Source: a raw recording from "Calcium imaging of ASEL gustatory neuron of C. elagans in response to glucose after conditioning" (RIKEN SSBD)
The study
Adult worms are fed overnight on NaCl-free plates with 100 mM glucose (conditioned) or without (naive), then held in a microfluidic device while glucose at the nose is stepped. Groups are naive wild type, conditioned wild type and conditioned unc-13(e51), a mutant defective in synaptic transmission.

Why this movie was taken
It is one of several naive wild-type recordings, the control group. It shows the head of one adult with the FRET calcium indicator YC2.60 in the taste neuron ASEL. Left: CFP; middle: YFP, same grey scale; right: YFP/CFP ratio, blue (1.4 or less, lower calcium) to red (3.0 or more, higher), brightness following total fluorescence. 241 frames, mean 0.547 s apart, about 131 s; 0.4 µm per pixel. Glucose starts at 15 mM, drops to 0 mM at about frame 101 (55 s) and returns to 15 mM at about frame 201 (109 s); these frames are inferred from the protocol. Images are aligned, background-subtracted and smoothed, without motion, bleaching or bleed-through correction. Movement and focus change brightness; colour at dim edges or in autofluorescent tissue is not a calcium readout.

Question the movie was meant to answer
In a naive worm, does the ASEL YFP/CFP ratio change when glucose is removed or returned, and if so, when and in which direction?

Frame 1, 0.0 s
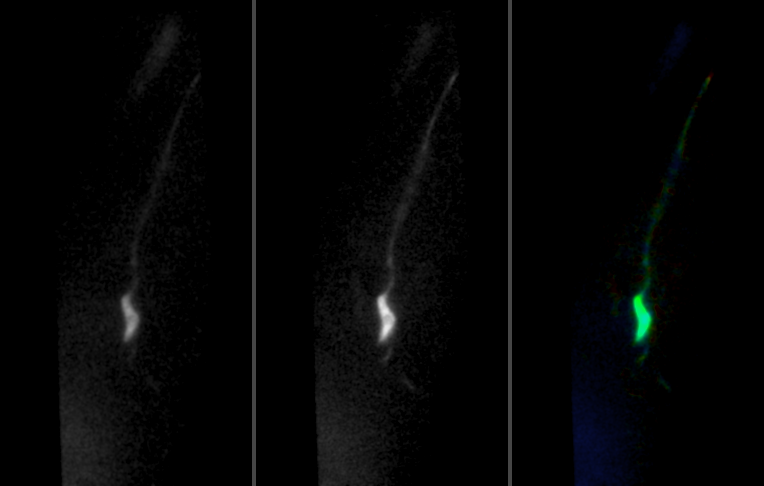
The cell being filmed is ASEL, the left member of a pair of amphid taste neurons. Its dendrite runs forward from the cell body to a ciliated ending exposed at the nose, and its axon joins the nerve ring, where it synapses onto interneurons. In other work, ASEL is excited mainly by rises in NaCl: the receptor guanylyl cyclase GCY-14 raises cGMP, which opens TAX-2/TAX-4 channels in the cilium, and the depolarisation opens EGL-19 voltage-gated calcium channels along the dendrite and soma [PMC6401061]. When calcium binds YC2.60, the sensor folds and passes more energy from CFP to YFP, so the ratio rises.

The experiment asks whether glucose steps alter ASEL calcium in a naive worm that has had no overnight pairing of glucose with salt-free food. The unc-13 group separately tests whether responses need synaptic input.

ASEL is now in 15 mM glucose, and its soma sits at a fairly uniform mid-scale ratio, near 2, well short of either extreme. That is the baseline for later comparison; one frame cannot show whether it is steady. The thin dendrite runs toward the nose but leaves the recorded field before its ciliated ending, so the sensory ending itself is not seen. The faint fragments behind the soma are probably axon. These processes, including the apparently higher-ratio stretch where the dendrite exits, are too dim for point readings of calcium.

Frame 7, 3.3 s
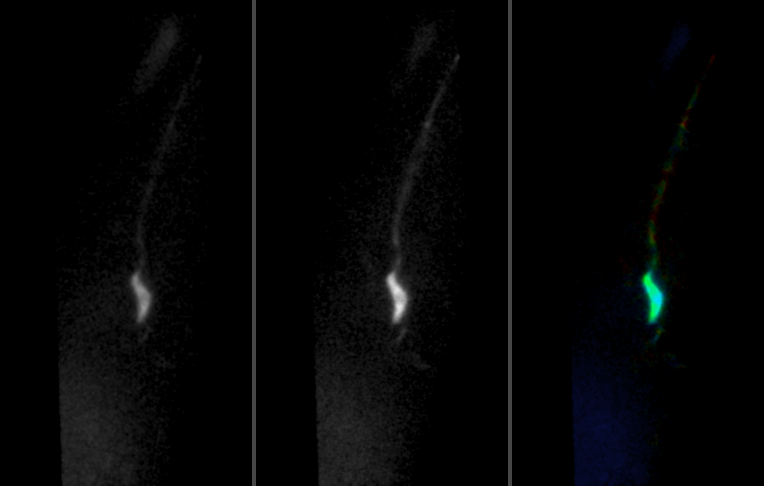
ASEL's somatic ratio eases down slightly while glucose is still at 15 mM, so this is not a response to the coming step. The soma looks fairly even at first, but from about 1 s it shifts gradually toward lower values, most clearly along one flank, while the other flank stays near the starting level. A small fall in resting calcium is possible, perhaps as voltage-gated entry declines and pumps clear calcium after an earlier disturbance or the start of illumination. Calcium in a soma this small should equilibrate across it within a fraction of a second, though, so a persistent side-to-side difference points at least partly to slight CFP/YFP misalignment or focus change. Early YFP bleaching could also lower the ratio.

The worm's head also slides forward, mostly in the first half second, carrying soma and dendrite together, probably through body-wall muscle activity. The baseline is therefore not yet settled, and small drifts like this should not be counted as glucose responses.

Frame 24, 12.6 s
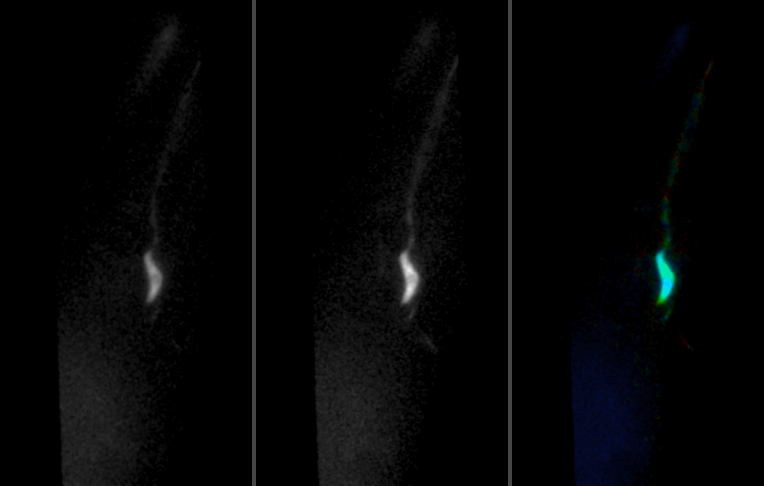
ASEL's somatic ratio falls a little further and then nearly levels off, all in constant 15 mM glucose. Most of the decline comes by about 7.6 s, and the soma then hovers near 1.8 through 12.6 s. The fall now includes the flank that had stayed higher, so misalignment alone explains it less well than it did at 3.3 s. CFP brightens by about 6% while YFP stays level, so there is no sign of YFP fading, and reduced FRET is the better reading. Resting calcium is probably settling to a lower level where pumping balances entry, perhaps as ASEL adapts to the start of illumination. The change is small, though, and CFP can also brighten slightly as focus shifts.

At 12.6 s the soma moves toward the nose and sideways by less than half its own length. The point where the dendrite disappears barely shifts, but that is the edge of the recorded field, so it cannot show whether the head shortened or slid. The slightly higher ratio at the soma's rear edge appears with this movement and is not convincing calcium entry.

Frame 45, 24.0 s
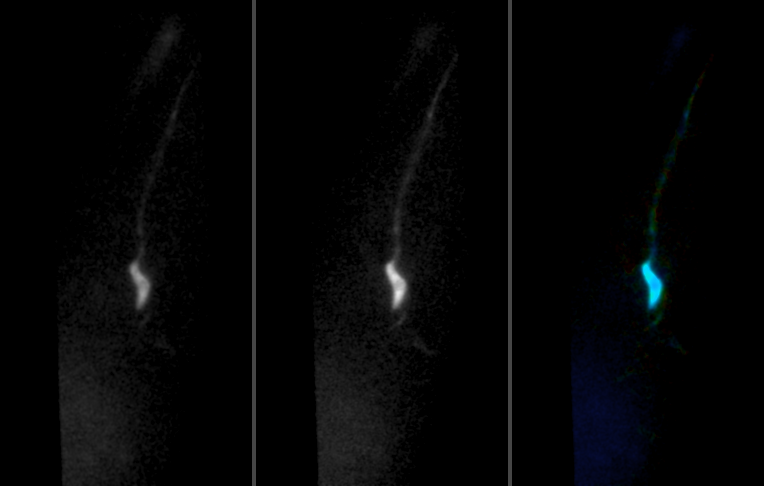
ASEL's somatic ratio makes a small excursion in constant 15 mM glucose: it rises to roughly 1.9–2.0 around 16 s, eases back, then drops to about 1.7 by 21.8 s and holds there at 24.0 s. A rise cannot come from YFP bleaching, so bleaching alone cannot explain the drift. Resting calcium may be wandering as graded membrane potential shifts voltage-gated entry against pumping, perhaps through spontaneous channel activity or network input.

Movement still clouds the rise, because the soma slides back from the nose until about 16 s. The later fall is better evidence of a real calcium decrease: the soma has nearly stopped moving along the head, the ratio drops across the whole cell and CFP brightens while YFP stays level, although focus change remains possible.

In this naive worm, then, the ratio varies by about 0.2–0.3 without a glucose step, and a convincing response must exceed that or be locked to the step.

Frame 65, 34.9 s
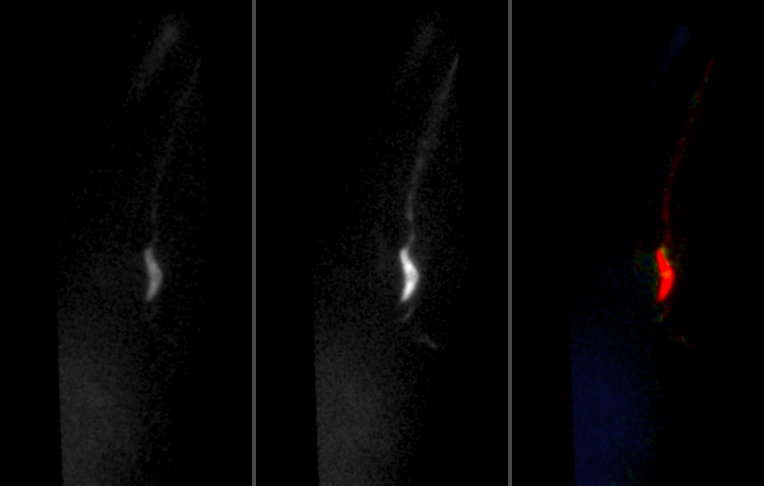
ASEL undergoes a large calcium rise although glucose is still nominally 15 mM. The somatic ratio climbs from about 1.7 to 2.2 by 27.8 s, pauses until about 29.5 s, then accelerates through about 2.6 at 33.3 s to near 3.0 at 34.9 s, where the scale's ceiling may hide the true level. CFP dims while YFP stays bright or strengthens, the reciprocal change expected from increased FRET, and tissue behind the cell keeps its low ratio. The dendrite shifts upward too, though it is dim.

The soma moves toward the nose only after 33.3 s, so movement cannot explain most of the climb. Depolarisation is probably drawing calcium in through voltage-gated channels faster than pumps remove it; spontaneous sensory activity, network or neuromodulatory input could drive this, and the movie cannot separate them.

The rise begins about 30 s before the inferred glucose removal, so it is probably not a response to it. My earlier 0.2–0.3 limit for step-free variation was far too small; timing must now carry more weight than amplitude.

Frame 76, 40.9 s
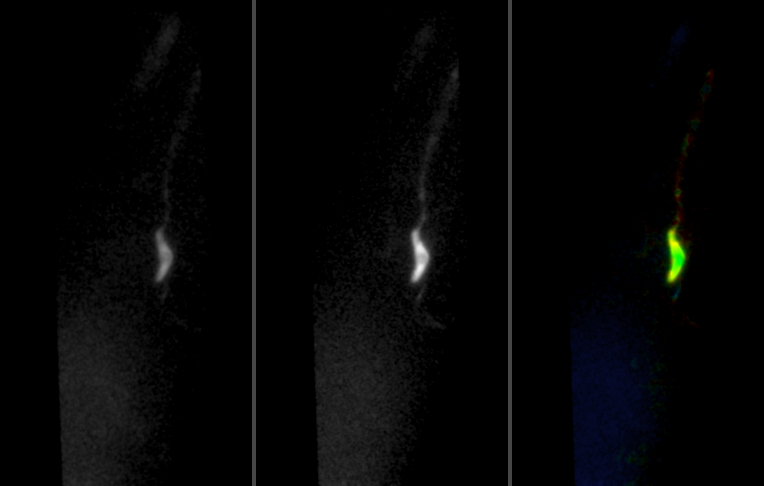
ASEL's calcium rise is now reversing, still in nominal 15 mM glucose. The soma's ratio, taken from CFP and YFP directly because the colour scale has reached its ceiling, holds near 3.1 until about 37.1 s, then falls through roughly 2.7 at 38.8 s to about 2.4 by 40.9 s. Depolarisation and voltage-gated entry have probably waned, letting pumps, exchangers and internal stores remove calcium faster than it enters. YC2.60 binds calcium very tightly, with a dissociation constant near 40 nM [PMC4243560], so the flat top may be sensor saturation, and free calcium may have begun falling earlier.

The dendrite's average ratio falls too, although single points along it remain too dim to trust. The soma keeps creeping toward the nose, so movement may add to the fall, but it also crept forward while the ratio stayed high. The lower ratio midway along the soma may be nuclear or optical, and is not evidence of local clearance.

Rise and fall together make this a transient rather than a lasting step, and the fall starts about 17 s before the inferred glucose removal.

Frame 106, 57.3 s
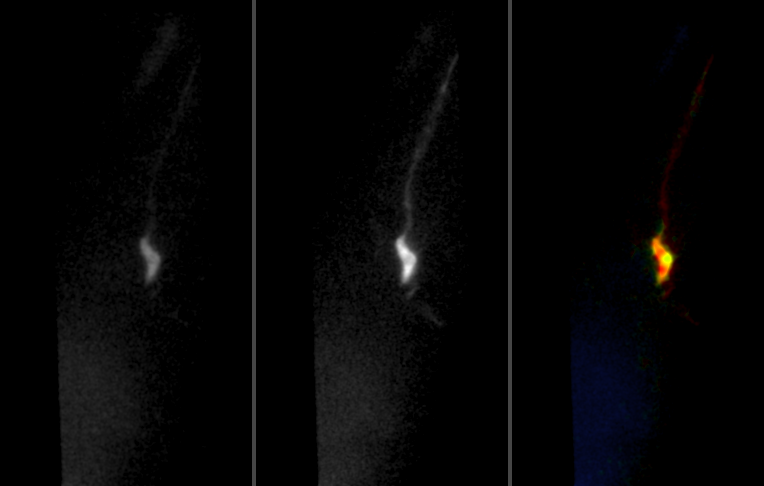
ASEL first completes its recovery, then shows a second, much faster calcium rise at the inferred glucose removal. Its somatic ratio falls smoothly from about 2.4 to 1.7 by 54.6 s, with a time constant near 7 s, matching the level before the first transient, so extrusion restored baseline and cumulative bleaching is not dominating. The new rise begins within one frame of the inferred switch: 1.7 at 54.6 s, 1.9 at 55.1 s, 2.3 at 55.7 s and about 2.8 by 56.8 s. CFP dims as YFP brightens, and the dendrite shifts upward along its length with no resolvable lag, while tissue behind stays low. The soma moves little through the rise, so motion is a poor explanation.

Removing glucose has probably depolarised ASEL, opening voltage-gated calcium channels. Whether its own cilium detects the drop, synaptic input relays it, or the flow switch itself contributes remains open. A second spontaneous transient is unlikely: the first took about 10 s to climb, this one under 3 s, and in three other naive recordings of this study ASEL's fastest rise begins within about a second of the same switch.

The lower-ratio spot in the widest part of the soma was already present at the first peak and at rest, so it is more likely a fixed feature, such as the nucleus or the cell's thickness, than calcium lagging locally.

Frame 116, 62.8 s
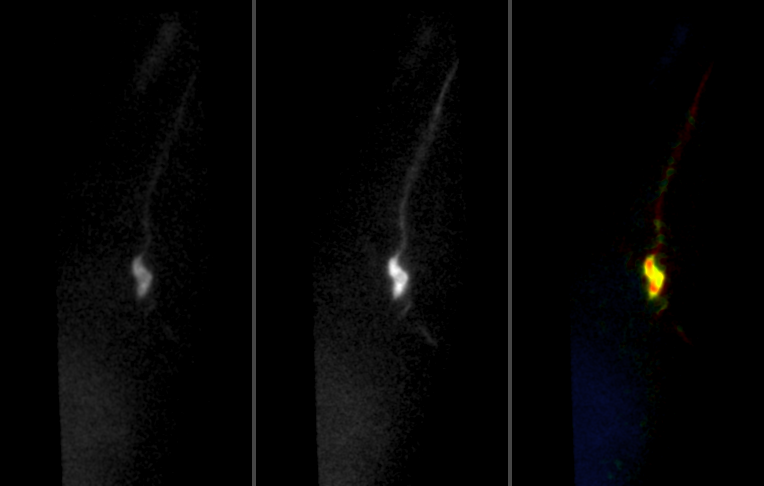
ASEL's calcium stays well above baseline after the inferred glucose removal, dipping and partly rebounding without recovering. Most of the soma reads about 2.7–2.9 until 59.5 s, falls to roughly 2.5 by 61.2 s, jumps back to about 2.75 at 62.2 s and is near 2.65 at 62.8 s, far above the 1.7 from which it rose. Partial closure of voltage-gated channels or sensory adaptation has probably reduced entry briefly, while continuing depolarisation keeps it above resting level. YC2.60's slow calcium release may prolong the signal, but would not by itself produce a renewed rise.

That rebound is not secure: the soma slides away from the nose throughout, moving most as the ratio recovers, so focus may contribute. The dendrite's average ratio stays raised, although point readings are mixed.

The mid-soma low spot persists while the ratio falls, as a fixed structural or optical feature should. The elevation, with glucose presumably still absent, fits an off-response, but does not exclude another spontaneous transient.

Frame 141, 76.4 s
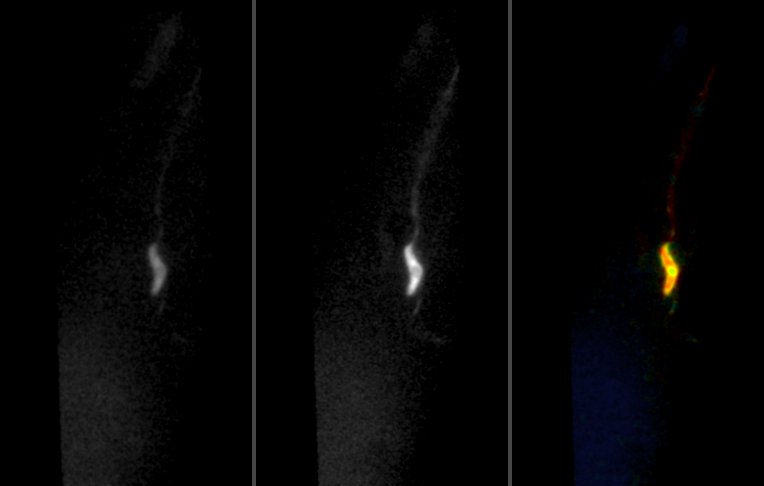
ASEL holds its calcium high rather than returning to baseline, with glucose presumably still absent. Its somatic ratio climbs to about 2.8 at 65.0 s and 2.9 at 66.1 s, stays near 2.85 until about 69 s, then settles around 2.7 from 71 s, reading about 2.7 at 76.4 s. The soma barely moves as the ratio climbs to its 66 s peak, and CFP is low while YFP is high, so the rebound is more credible. The smaller swings that follow have side-to-side differences, so channel misalignment may contribute to them.

Calcium entry is probably almost balancing extrusion, as sustained depolarisation keeps some voltage-gated channels open. The sensor's slow calcium release alone should give a steady decline, not a plateau. The first transient fell well within 10 s of its peak; this one has lasted about 20 s, which strengthens the case for an off-response, although prolonged spontaneous or network-driven activity remains possible.

Between about 75 and 76.4 s the soma shifts mainly sideways and looks longer and slightly narrower, probably because head muscle has moved or turned it. The low spot at its bend persists, as a fixed feature would.

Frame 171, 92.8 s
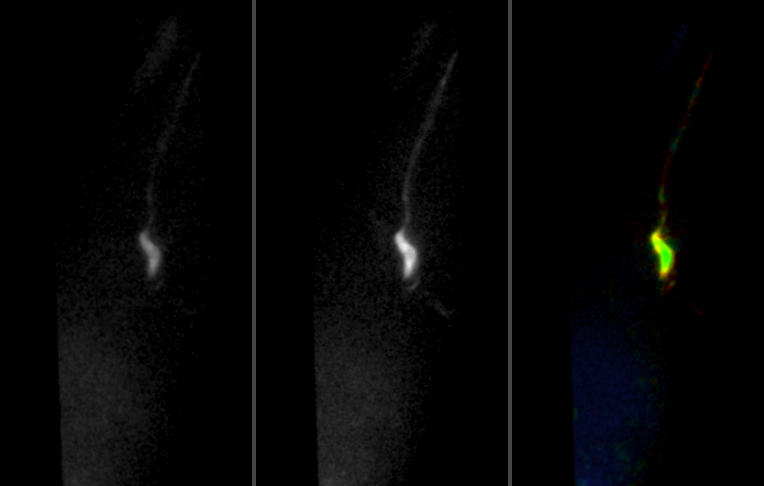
ASEL's calcium steps down partway while glucose is presumably still absent, so the decline is not triggered by its return. The somatic ratio rises again to about 2.8–2.85 and holds there until about 80.8 s, falls to roughly 2.5 by 84.6 s, then largely levels off at 2.4–2.5 through 92.8 s, still well above the 1.7 baseline. Entry has probably weakened until extrusion balances it at a lower level, through sensory adaptation, inactivation of voltage-gated channels or reduced network drive; the movie cannot separate these.

The soma slides toward the nose during the same few seconds, so movement may add to the step. CFP brightens as YFP dims, however, and the lower level then holds through later shifts in either direction, so a calcium fall is likely. Brighter points along the dendrite keep nearly the same distance from the soma, which suggests that the whole head slides. The front of the soma stays slightly higher than the rear, probably an optical difference.

The elevation has now outlasted the first transient by far, which favours an off-response but does not prove one. Any further fall at glucose return must be judged against this decline.

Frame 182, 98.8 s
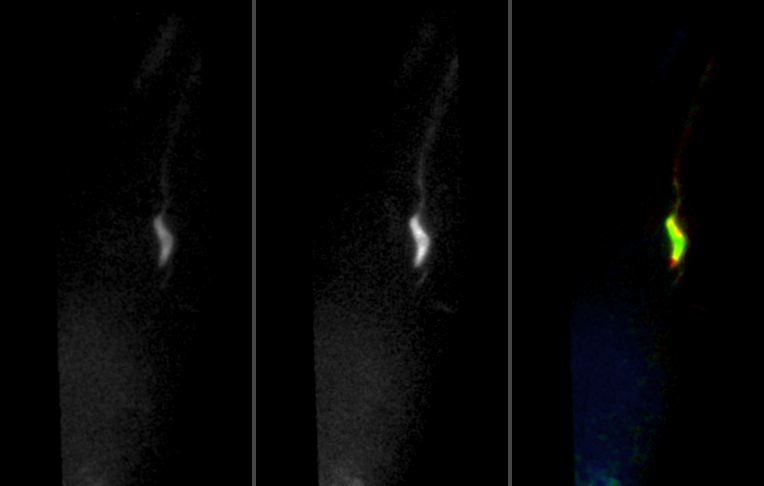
ASEL holds its calcium at the lower plateau, with no clear net change while glucose is presumably still absent. Most of the soma stays near 2.3–2.5, still well above the 1.7 baseline, so weakened entry and extrusion are probably close to balance again. The decline I described at 92.8 s has therefore paused rather than continuing toward rest, as would be expected from partial adaptation with some depolarisation remaining. Steady network drive could do the same.

The front of the soma reads higher through about 96 s, the difference then evens out, and by 98.8 s the highest reading is at the rear tip. That reversal supports an optical origin rather than a local calcium store or entry site. The rear-tip rise comes as the soma moves toward the nose and sideways and the dendrite blurs, probably because head muscle has contracted and shifted the cell's focus.

This gives a fairly steady level, about 10 s before the inferred glucose return, against which to judge that step.

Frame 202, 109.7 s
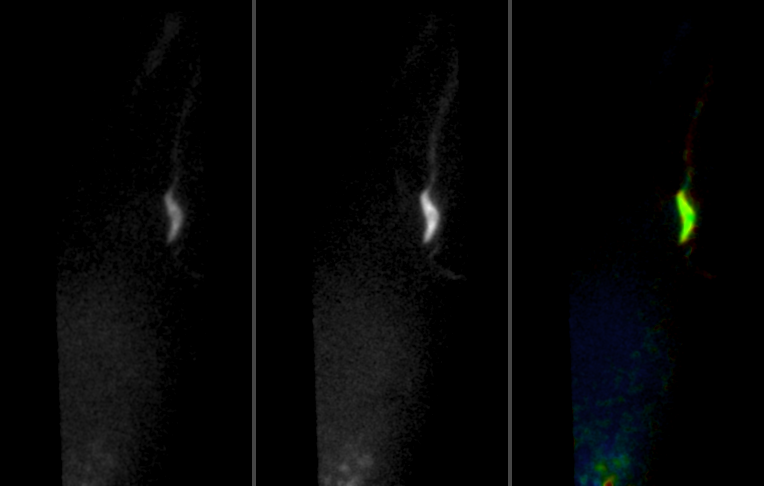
ASEL keeps its calcium on the lower plateau right up to the inferred glucose return at about 109 s. Most of the soma reads roughly 2.3–2.5 throughout, about 2.4 at 108.1 s and still close to that at 109.7 s, well above the 1.7 baseline. Partly adapted depolarisation is probably still sustaining enough calcium entry to offset extrusion, more than 50 s after the rise began. The high rear-tip reading is largely gone by 102.6 s as the soma slides back from the nose, so it was optical rather than local calcium entry.

From about 108.5 s, just before the inferred switch, the soma lurches toward the nose by almost its own length. The axon fragments and the tissue behind move with it, and bright granules, probably in the gut, enter the rear of the field, so the worm's whole front end is sliding forward. The dendrite looks shorter mainly because more of it has passed out of the field. The ratio changes by less than 0.1 through this lurch, so movement of this size does not by itself mimic a calcium swing. No response to glucose return can be resolved yet; only a continued fall would support one.

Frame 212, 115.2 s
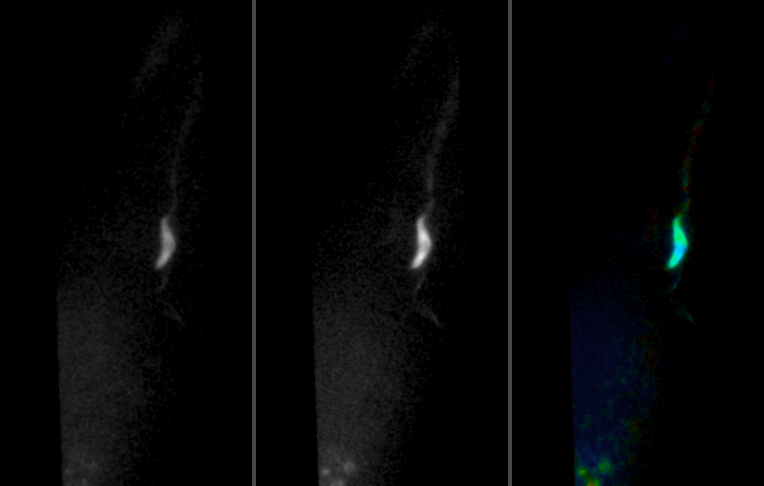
ASEL's calcium is now falling from the lower plateau toward rest, starting about a second after the inferred glucose return. The somatic ratio slips from about 2.4 at 109.7 s to 2.3 at 110.3 s and 2.2 by 111.3 s, then continues through roughly 2.0 at 113.5 s to about 1.9 by 115.2 s, not yet the 1.7 baseline. CFP strengthens relative to YFP, as expected when YC2.60 releases calcium. The soma moves toward the nose until about 112 s and then slides back, yet the ratio falls in both phases, so movement is a poor explanation.

Glucose has probably removed the remaining depolarisation, closing voltage-gated channels so that extrusion dominates; the pace resembles the first transient's recovery. This fits an off-response ended by glucose return. A somewhat smaller drop, about 0.35, began near 80 s without a step, so continuing adaptation or reduced network drive could also produce it. Timing argues against that: in three other naive recordings the ratio also turns down within a few seconds of this switch.

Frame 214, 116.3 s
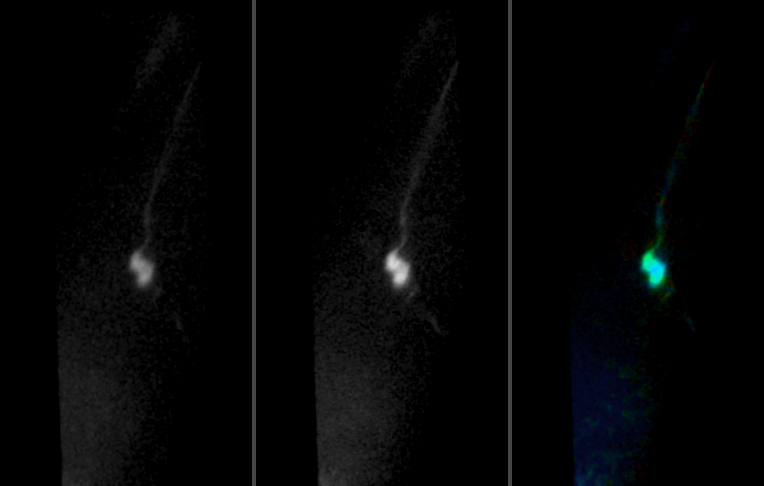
ASEL holds the lower calcium level it had reached by 115.2 s while the head slides back sharply around it. The somatic ratio stays near 1.9, above the 1.7 baseline, so no further fall can be resolved in about one second. YC2.60's slow calcium release would also blur so brief a change.

The main event is mechanical. The soma barely moves until 115.7 s, then by 116.3 s it jumps back from the nose and sideways, and goes from a long, bent shape to a compact, rounded one. The tissue behind retreats too, and more of the dendrite comes back into the field, so the worm has probably pulled its head back, turning the cell toward a more end-on view. The dendrite looks longer mainly because less of it is cut off at the field's edge.

The ratio survives this large change of position and outline, which supports the preceding fall as real calcium loss rather than a focus effect. The slightly lower mid-soma region persists in the new shape, so a fixed feature such as the nucleus remains possible, but lag would not explain it while calcium falls.

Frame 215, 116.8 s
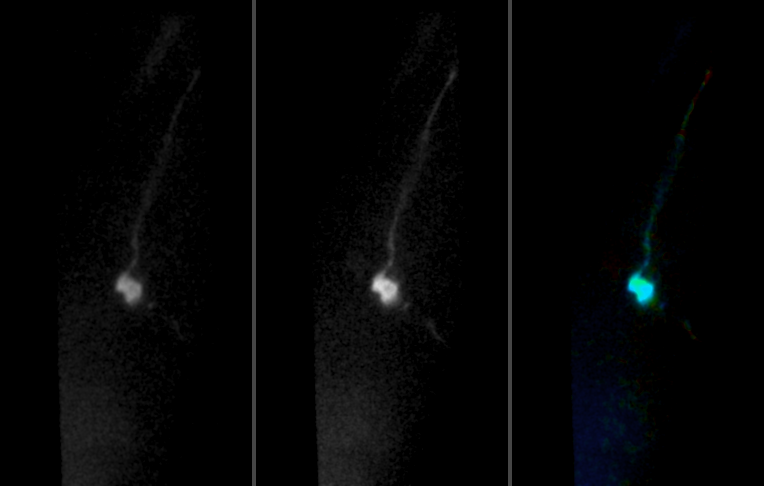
ASEL's somatic ratio slips further toward rest, to about 1.8, as the head continues to slide back. The fall would fit continued calcium extrusion after voltage-gated entry has weakened, bringing the cell close to its 1.7 baseline about 8 s after the inferred glucose return. A drop of roughly 0.1 in half a second is no larger than earlier movement-linked flicker, however, so this step alone is not secure evidence of calcium loss.

The soma moves farther from the nose and sideways and becomes rounder still, and the tissue behind retreats with it. More of the dendrite comes into the field, but its landmarks sit no farther from the soma than before, so the worm is probably withdrawing its head rather than stretching it. The lower readings now spread over most of the soma, leaving a slightly higher patch toward its front, which fits a changing view of the cell better than a local calcium source.

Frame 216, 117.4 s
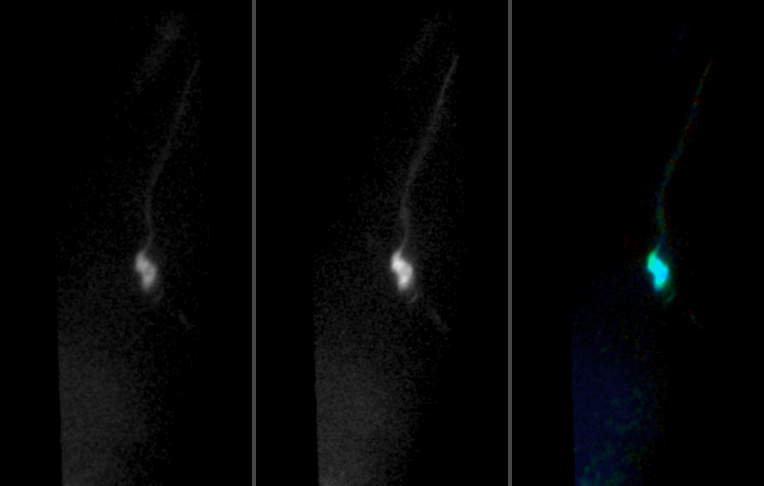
ASEL stays near rest, with no clear further calcium change: most of the soma still reads about 1.8, roughly 8 s after the inferred glucose return. The lower level persists although the head movement has reversed, which modestly strengthens the view that the slip at 116.8 s was calcium loss rather than only a changed view of the cell. Voltage-gated entry is probably low, with extrusion holding calcium just above the 1.7 baseline, but half a second is too short for this sensor to reveal more.

The soma swings back toward the nose and sideways and begins to regain its long shape. The axon fragments and the tissue behind advance too, and more of the dendrite passes out of the field, so the head has probably slid forward again, ending the withdrawal. The slightly higher rims at the soma's front and rear come with this movement, so neither shows local calcium change.

